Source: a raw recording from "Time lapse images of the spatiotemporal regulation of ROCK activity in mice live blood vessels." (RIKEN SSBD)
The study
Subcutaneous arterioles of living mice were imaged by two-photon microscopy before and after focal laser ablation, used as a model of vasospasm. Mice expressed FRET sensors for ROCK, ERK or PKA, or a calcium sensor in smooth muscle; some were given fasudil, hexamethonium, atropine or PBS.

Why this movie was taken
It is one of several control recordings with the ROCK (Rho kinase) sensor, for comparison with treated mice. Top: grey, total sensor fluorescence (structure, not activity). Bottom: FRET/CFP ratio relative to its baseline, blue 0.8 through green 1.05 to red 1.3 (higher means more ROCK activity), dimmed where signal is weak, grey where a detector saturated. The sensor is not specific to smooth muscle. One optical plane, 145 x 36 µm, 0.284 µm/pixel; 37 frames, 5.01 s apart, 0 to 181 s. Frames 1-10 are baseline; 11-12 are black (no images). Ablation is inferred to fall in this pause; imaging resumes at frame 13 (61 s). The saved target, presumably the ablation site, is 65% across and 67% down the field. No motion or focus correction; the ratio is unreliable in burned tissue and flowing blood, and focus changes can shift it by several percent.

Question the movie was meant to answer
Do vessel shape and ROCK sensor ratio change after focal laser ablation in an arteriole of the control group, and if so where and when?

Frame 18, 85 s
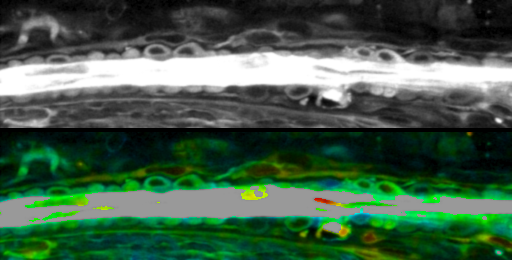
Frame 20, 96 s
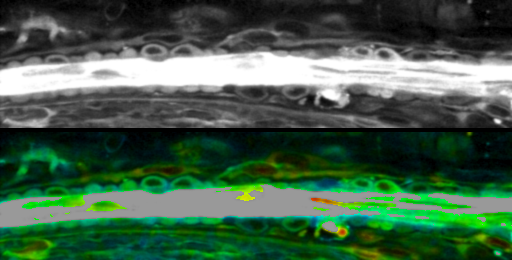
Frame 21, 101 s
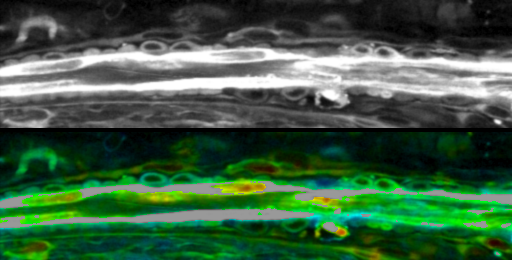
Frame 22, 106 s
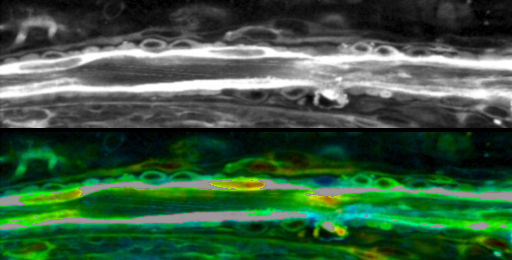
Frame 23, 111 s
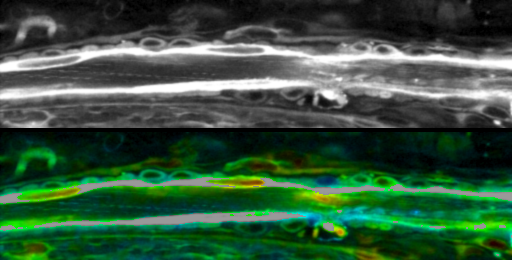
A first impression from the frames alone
Spasm gives way segment by segment, with a snap-like opening on the left and no visible loosening beforehand. Seen: the segment beyond the wound widens gradually from about 85 s. The left segment is still one closed saturated band at 96 s, yet has a tapered lumen of about 4-6 µm at 101 s. In the close-up, left muscle profiles on both walls are still plump and beaded at 90-96 s, so they show no gradual relaxation before the jump. The far left end widens last, by about 111 s. Established: a vessel whose muscle tension exceeds its internal pressure can close, and may reopen unstably. Inference: the left segment may have crossed a critical opening pressure, possibly with endothelial surfaces pressed together that had to peel apart, while the far segment relaxed smoothly. One vessel can then show two modes of recovery.

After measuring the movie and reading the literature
Clamped artery pops open within five seconds
After a laser wound made a tiny mouse artery clamp shut, one stretch stayed shut with almost no sign of loosening and then opened along its visible length within about five seconds, while the stretch beyond the wound had already been widening for some 15 to 20 seconds.

The test that would decide the mechanism, pressure and muscle tension during reopening, cannot be run here. What can be counted is how the vessel opens.

After focal laser injury this arteriole clamps shut across the field. On the left, 0 of 35 measured columns have a lumen at 96 s and 35 of 35 have one at 101 s; the median lumen is 4.0 um and the outer width has stepped from 9.1 to 11.4 um. Muscle profiles outside the saturated band, still for three frames, move outward on both walls at once. Widening then decays over several frames. Beyond the wound, 14 of 15 columns had already widened by more than 0.5 um in the 15 s before.

The first reader's account needs narrowing. Every segment first shows a lumen at 101 or 106 s, so the order is one of wall widening, not of opening; the far left opens with the rest and stays about 2 um wide until 111 s. 'No loosening' is true of the median only: 15 of 35 left columns widened slightly beforehand, and a dark lens in the closed band grew just before opening.

Could the imaging have produced this? It is one optical plane, smoothed and saturated, sampled every 5 s. A slit below resolution could be hidden, and a relaxation shorter than 5 s would look like a snap. A plane shift is unlikely: background correlation is ordinary, tissue moves outward on both sides and wall area is roughly kept (65 um2 closed, 75-89 open).

Abrupt opening repeats clearly in 2 of 5 other movies. In unsaturated 191128_6c, far-left columns go from 4 to 25 of 26 open in 3.3 s, with prior widening in 1 of 26, while the wound region opens slowly. In 200115_3b both sides jump together, shut again and reopen (12, 0, then 12 of 12 right columns), which supports a threshold but not two modes as a rule. One PBS movie is suggestive; one control cannot be scored; the single fasudil vessel shows no prolonged closure away from the wound. No other movie clearly shows widening of one side before the other snaps.

The best account is the known instability of muscular small vessels, closed while wall tension exceeds pressure and opening fast once the balance tips (PMC12941644). The trigger is untested: relaxation beyond the wound or pressure returning from outside the field would both fit, and flow direction could not be measured. Endothelial peeling is untested.

The source paper was not found. What may be new is the direct view in a wounded single vessel, not the physiology. Faster imaging with a plasma dye and a calcium sensor would decide.

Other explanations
1. Re-pressurisation from outside the field, with no local threshold: an upstream or branch spasm releases and fills a closed segment. For: near-simultaneous first patency in all segments of the main movie and on both sides in 200115_3b; decaying inflation. Against: does not by itself explain why the right wall widened first. About 0.27 as the whole story; it could equally be the trigger in the threshold account.
2. Fast muscle relaxation within one or two frames. For: 15 of 35 left columns widened >0.5 um before opening; later widening is smooth. Against: median flat over eight frames, far left narrowing (0 of 10 widened), open-shut-open in 200115_3b. About 0.08.
3. Plane shift from a grazing to a central cut. For: one optical plane; a nucleus near x 250 goes from en-face-looking to edge-on at frame 21; wall area not perfectly conserved (65 to 89 um2). Against: ordinary background correlation, outward displacement on both sides, lasting opening, repeat in another vessel. About 0.03.
4. Saturation hiding a slit before frame 21. A sub-resolution slit cannot be excluded, but outer width jumps too and unsaturated 191128_6c behaves alike. About 0.02.

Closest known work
Nearest: PMC12941644 (opened passages), review of critical closing pressure. Same: arterioles shut when muscle tension exceeds lumen pressure, the transition is threshold-like, and beds reopen one after another as pressure exceeds each threshold; cites Burton 1951 and Nichol 1951. Differs: rests on whole-bed inference and says direct single-arteriole recordings in humans are lacking. Left as new: a direct view of single-frame reopening after wounding, with unequal behaviour along one vessel.
PMC9481242 (opened passages): optogenetic constriction of brain arterioles briefly stops flow, which returns on dilation; laser injury can cause widespread constriction. Differs: no abrupt reopening in the passages read.
PMC13554859 (not opened, search abstract): abrupt return of patency in coronary spasm after nitroglycerin; human conduit artery, drug-induced.
PMC3908953 (opened passages): small-artery model; instability there concerns remodelling and networks.
PMC8339585 (opened, no match for the terms).

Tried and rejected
Streak-slope analysis for flow direction: correlation peaks at zero shift in most movies, so upstream and downstream were not assigned. Fixed-threshold widths were replaced by peak-normalised widths. Widths near the wound and in 200115_3b near its wound are unreliable because of debris. The peak-normalised measure is noisy in 191128_6c before opening (3-5 of 26 columns falsely or truly 'open') and in PBS_200707_03. 191229_1a drifts too much to score. Plane shift and saturation were tested and judged insufficient. The ROCK ratio was not used because the closed band is saturated. The first draft's 'no sign of loosening' and its count of the two-mode pattern were narrowed after the per-column test.

